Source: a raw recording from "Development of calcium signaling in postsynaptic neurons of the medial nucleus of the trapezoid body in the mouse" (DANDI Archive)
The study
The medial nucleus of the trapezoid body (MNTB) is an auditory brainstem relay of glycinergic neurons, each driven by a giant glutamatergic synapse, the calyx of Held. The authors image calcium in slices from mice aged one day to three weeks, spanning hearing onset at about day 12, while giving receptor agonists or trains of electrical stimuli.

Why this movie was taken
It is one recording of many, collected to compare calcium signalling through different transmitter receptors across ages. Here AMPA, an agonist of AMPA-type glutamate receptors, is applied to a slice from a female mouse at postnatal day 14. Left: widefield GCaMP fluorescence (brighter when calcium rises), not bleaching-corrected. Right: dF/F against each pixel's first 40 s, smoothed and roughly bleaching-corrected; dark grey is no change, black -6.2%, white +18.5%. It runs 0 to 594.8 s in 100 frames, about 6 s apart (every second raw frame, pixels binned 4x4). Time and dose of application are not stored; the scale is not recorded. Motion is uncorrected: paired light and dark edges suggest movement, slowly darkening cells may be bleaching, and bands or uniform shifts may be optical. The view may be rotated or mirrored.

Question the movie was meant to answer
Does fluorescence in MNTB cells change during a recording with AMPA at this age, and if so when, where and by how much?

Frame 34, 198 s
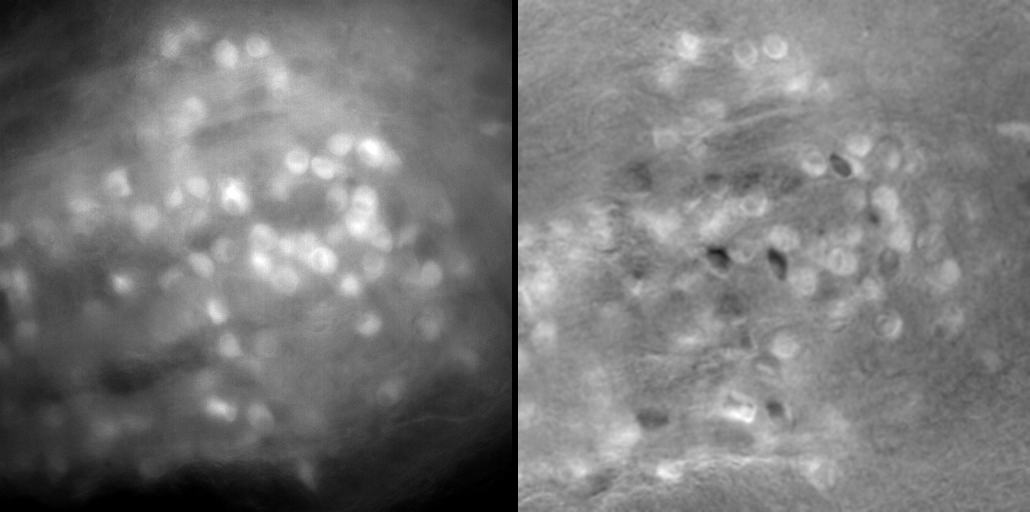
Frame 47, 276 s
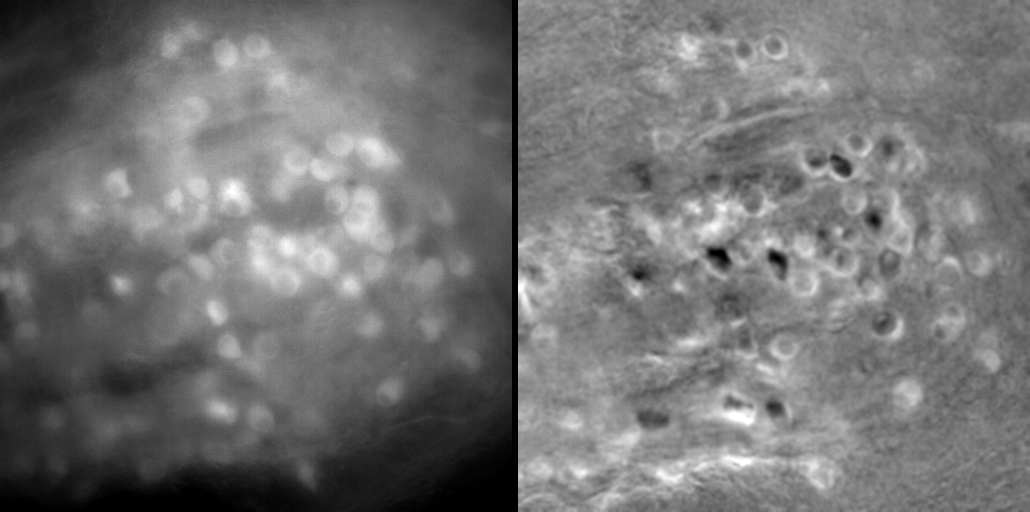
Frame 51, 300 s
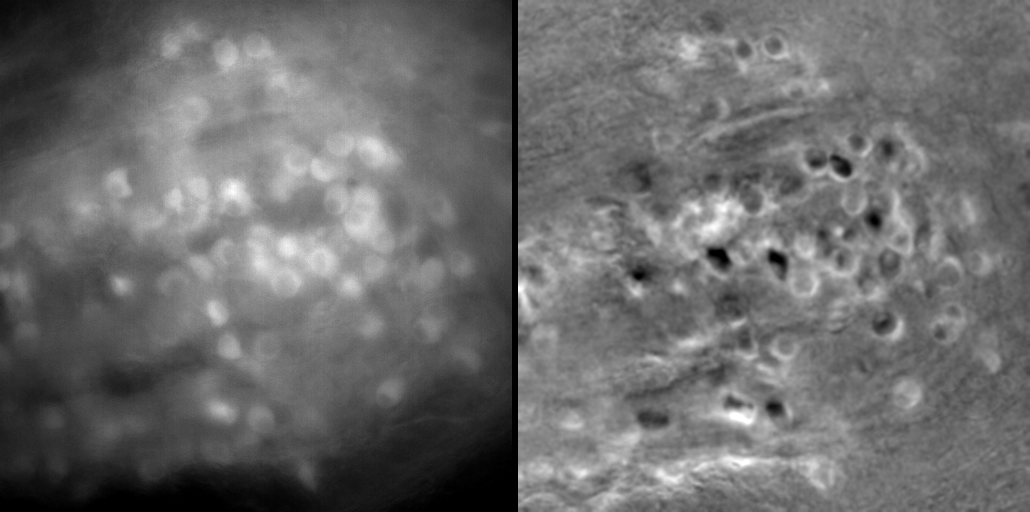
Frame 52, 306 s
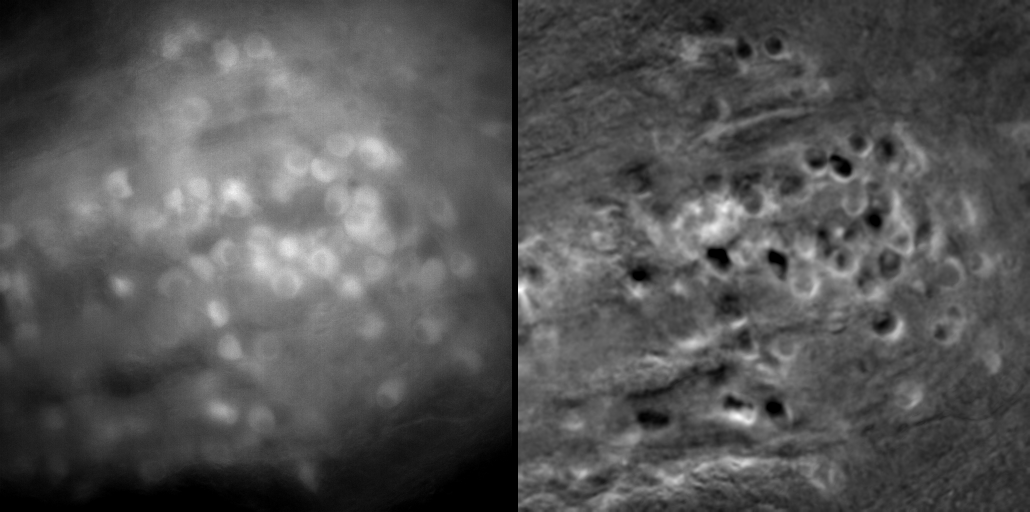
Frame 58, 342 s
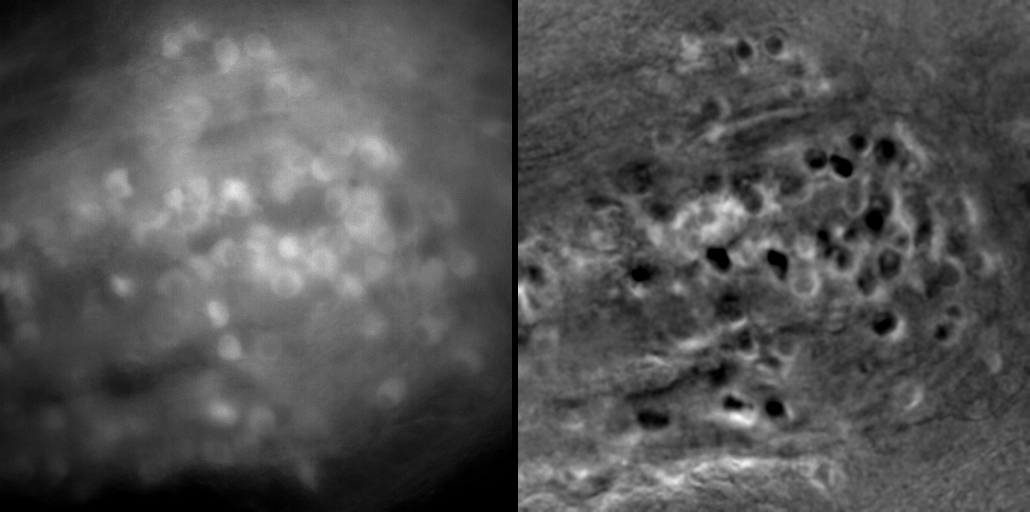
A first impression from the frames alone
Uniformly bright responders turn into rings with dark centres and light rims. Frames: cells that brightened across the body by about 198 s show light rims around darkening centres from about 216-234 s, and many centres later fall below their own baseline. Rims surround many cells on several sides, so sideways drift alone fits poorly. Inference: a soma expanding outward would brighten pixels just outside its old edge and dilute indicator at its centre, so the ring may report swelling from sustained ion and water entry. A centre left dim by nucleus-excluded GCaMP, or a focus shift, is an alternative. Basis for the mechanism is inference; no structural channel exists.

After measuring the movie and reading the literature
Some cells become rings; swelling not established
In one recording with AMPA, about 10 of 65 brainstem neurons turn from filled discs into rings in the difference image, but whether the cells swell, the tissue slips through the plane of focus or nuclei come into view cannot be settled from this movie.

The tests that would decide the cause, a z-stack, a structural channel and a vehicle recording, are not available, and the size test that favoured swelling failed when reversed. What is seen is this. MNTB neurons in this P14 slice brighten from about 156 s, and some then change pattern in the difference image: none of 65 clear somata was a ring at 198 s, 13 were at about 258 s and 10 at 276 s, with rims above a noise bound near 1.1 points. It is a minority course: 7 of 29 responders held a ring, as did 2 of 28 non-responders. Dark centres developed in 19 of 28 non-responders and 15 of 29 responders, so they are not a mark of having responded; bleaching may contribute. Sideways drift is not the main cause, since rings survive tracking.

Swelling is the attractive reading, because related agonists swell neurons elsewhere. Cells chosen at the start widened 11% by 276 s (24 larger, 6 smaller), those in the NMDA movie did not, and artificial blurring did not mimic it. By my tally 17 of 54 widened with edges at least as steep. But cells chosen at 276 s and followed backward gave 4% (20 larger, 16 smaller), and those chosen at 342 s none. Non-responders widened at least as much as responders, and a 3% widening preceded the calcium rise. A few per cent of true swelling remains possible.

A changing focal section is my leading explanation, at about one in two. Fitted edge blur rises by a fifth at 276 s and by half at 421 s, contrast falls in some areas and rises in others, one soma comes into view while others fade, and nucleus-like dark discs appear. Against it, the fine-to-coarse contrast ratio hardly changes (0.97-0.99), only about half the cells blurred by more than 10%, and the first rings come before contrast falls overall. Axial movement is inferred. Slice edema can carry neurons out of a fixed focal plane (PMC6305551), so swelling of tissue may be what moves them, or simple mechanical drift.

The claim covers this movie only. Rings were not counted in the other five; one of them, P21 AMPA, shows similar rims by eye. The source text searched mentions neither swelling nor focus loss. What is left is a caution: late below-baseline signals here need not mean calcium below rest. Z-stacks of the tdTomato that these mice also express would separate the explanations.

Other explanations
(1) Soma swelling with indicator dilution, about 25% as the main cause, and possibly a contributor. FOR: cells chosen early and edge-preserved widen x1.11 at f47 (24 up, 6 down, p 0.0014), already x1.08 at f37; NMDA movie x1.01; artificial blur does not enlarge this radius (medians 0.96-1.00); y143,x340 and y345,x228 widen with sharp edges. AGAINST: chosen late and followed backward the same movie gives x1.04 (20 up, 16 down, p 0.62) and from f58 x0.99 (12 up, 18 down); non-responders enlarged at least as much (x1.155, n12) as responders (x1.096, n21) at f47; radius was already x1.03 (16 up, 6 down, p 0.05) at f21, before the calcium rise, as it was in the NMDA movie. Caveat: late selection favours cells sharp late, so the reverse test bounds but does not exclude a few per cent of swelling. The NMDA movie had a weak response and no comparable loss of contrast, so it does not separate swelling from focus. (2) Nucleus-excluded GCaMP exposed as cytosolic signal declines, without movement, about 15%: off-centre dark discs fit; wider edges and changed blur do not. (3) Differential bleaching, about 5% alone, a contributor to late dark centres. (4) Sideways drift, about 5%: rings survive tracking.

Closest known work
PMC6305551 (opened by passages) is nearest: oxygen-glucose deprivation swells cortical slices, moving neurons vertically and sideways so that some leave and others enter a fixed focal plane. Same kind of optical consequence; different insult, region and slower course (14 um vertical at 7 min), and no calcium rings in the passages read. PMC8536653 (opened by passages): review stating that NMDA, domoic acid and veratridine swell neurons in slices; related biology, not AMPA in MNTB. PMC3758302 (opened by passages): NMDA enlarges cultured cortical neurons within minutes, perimeter +30%; size was measured, different agonist and preparation. PMC5611379, PMC12867824: search result only. No MNTB AMPA swelling study appeared. Left as new: only a count of ring-like difference images in one movie, cause unsettled.

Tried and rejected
Disc-plus-blur fits recovered synthetic swelling and defocus, but real radii were scattered (x1.08, IQR 0.93-1.16 at f47) and amplitude, radius and blur trade off. Integrated signal as a conservation test: confounded by calcium. Forward edge radius looked like swelling but failed reverse selection. Response versus ring index: correlation -0.56, which goes against a simple link but shares the centre value on both sides, so not used. Raw-data handling as a cause: 4x4 binning, dropping every second frame and 8-bit display cannot place a rim; 1.5 px smoothing in the right panel and my 3-5-frame averages (about 18-30 s) can soften it; the panel's regional bleaching correction can shift levels but rings are also in the uncorrected fluorescence. Widefield imaging sums out-of-focus light, so an axial shift can itself make a rim, and this was not excluded. Gamma direction checked against the right panel (slope 1.01-1.06).

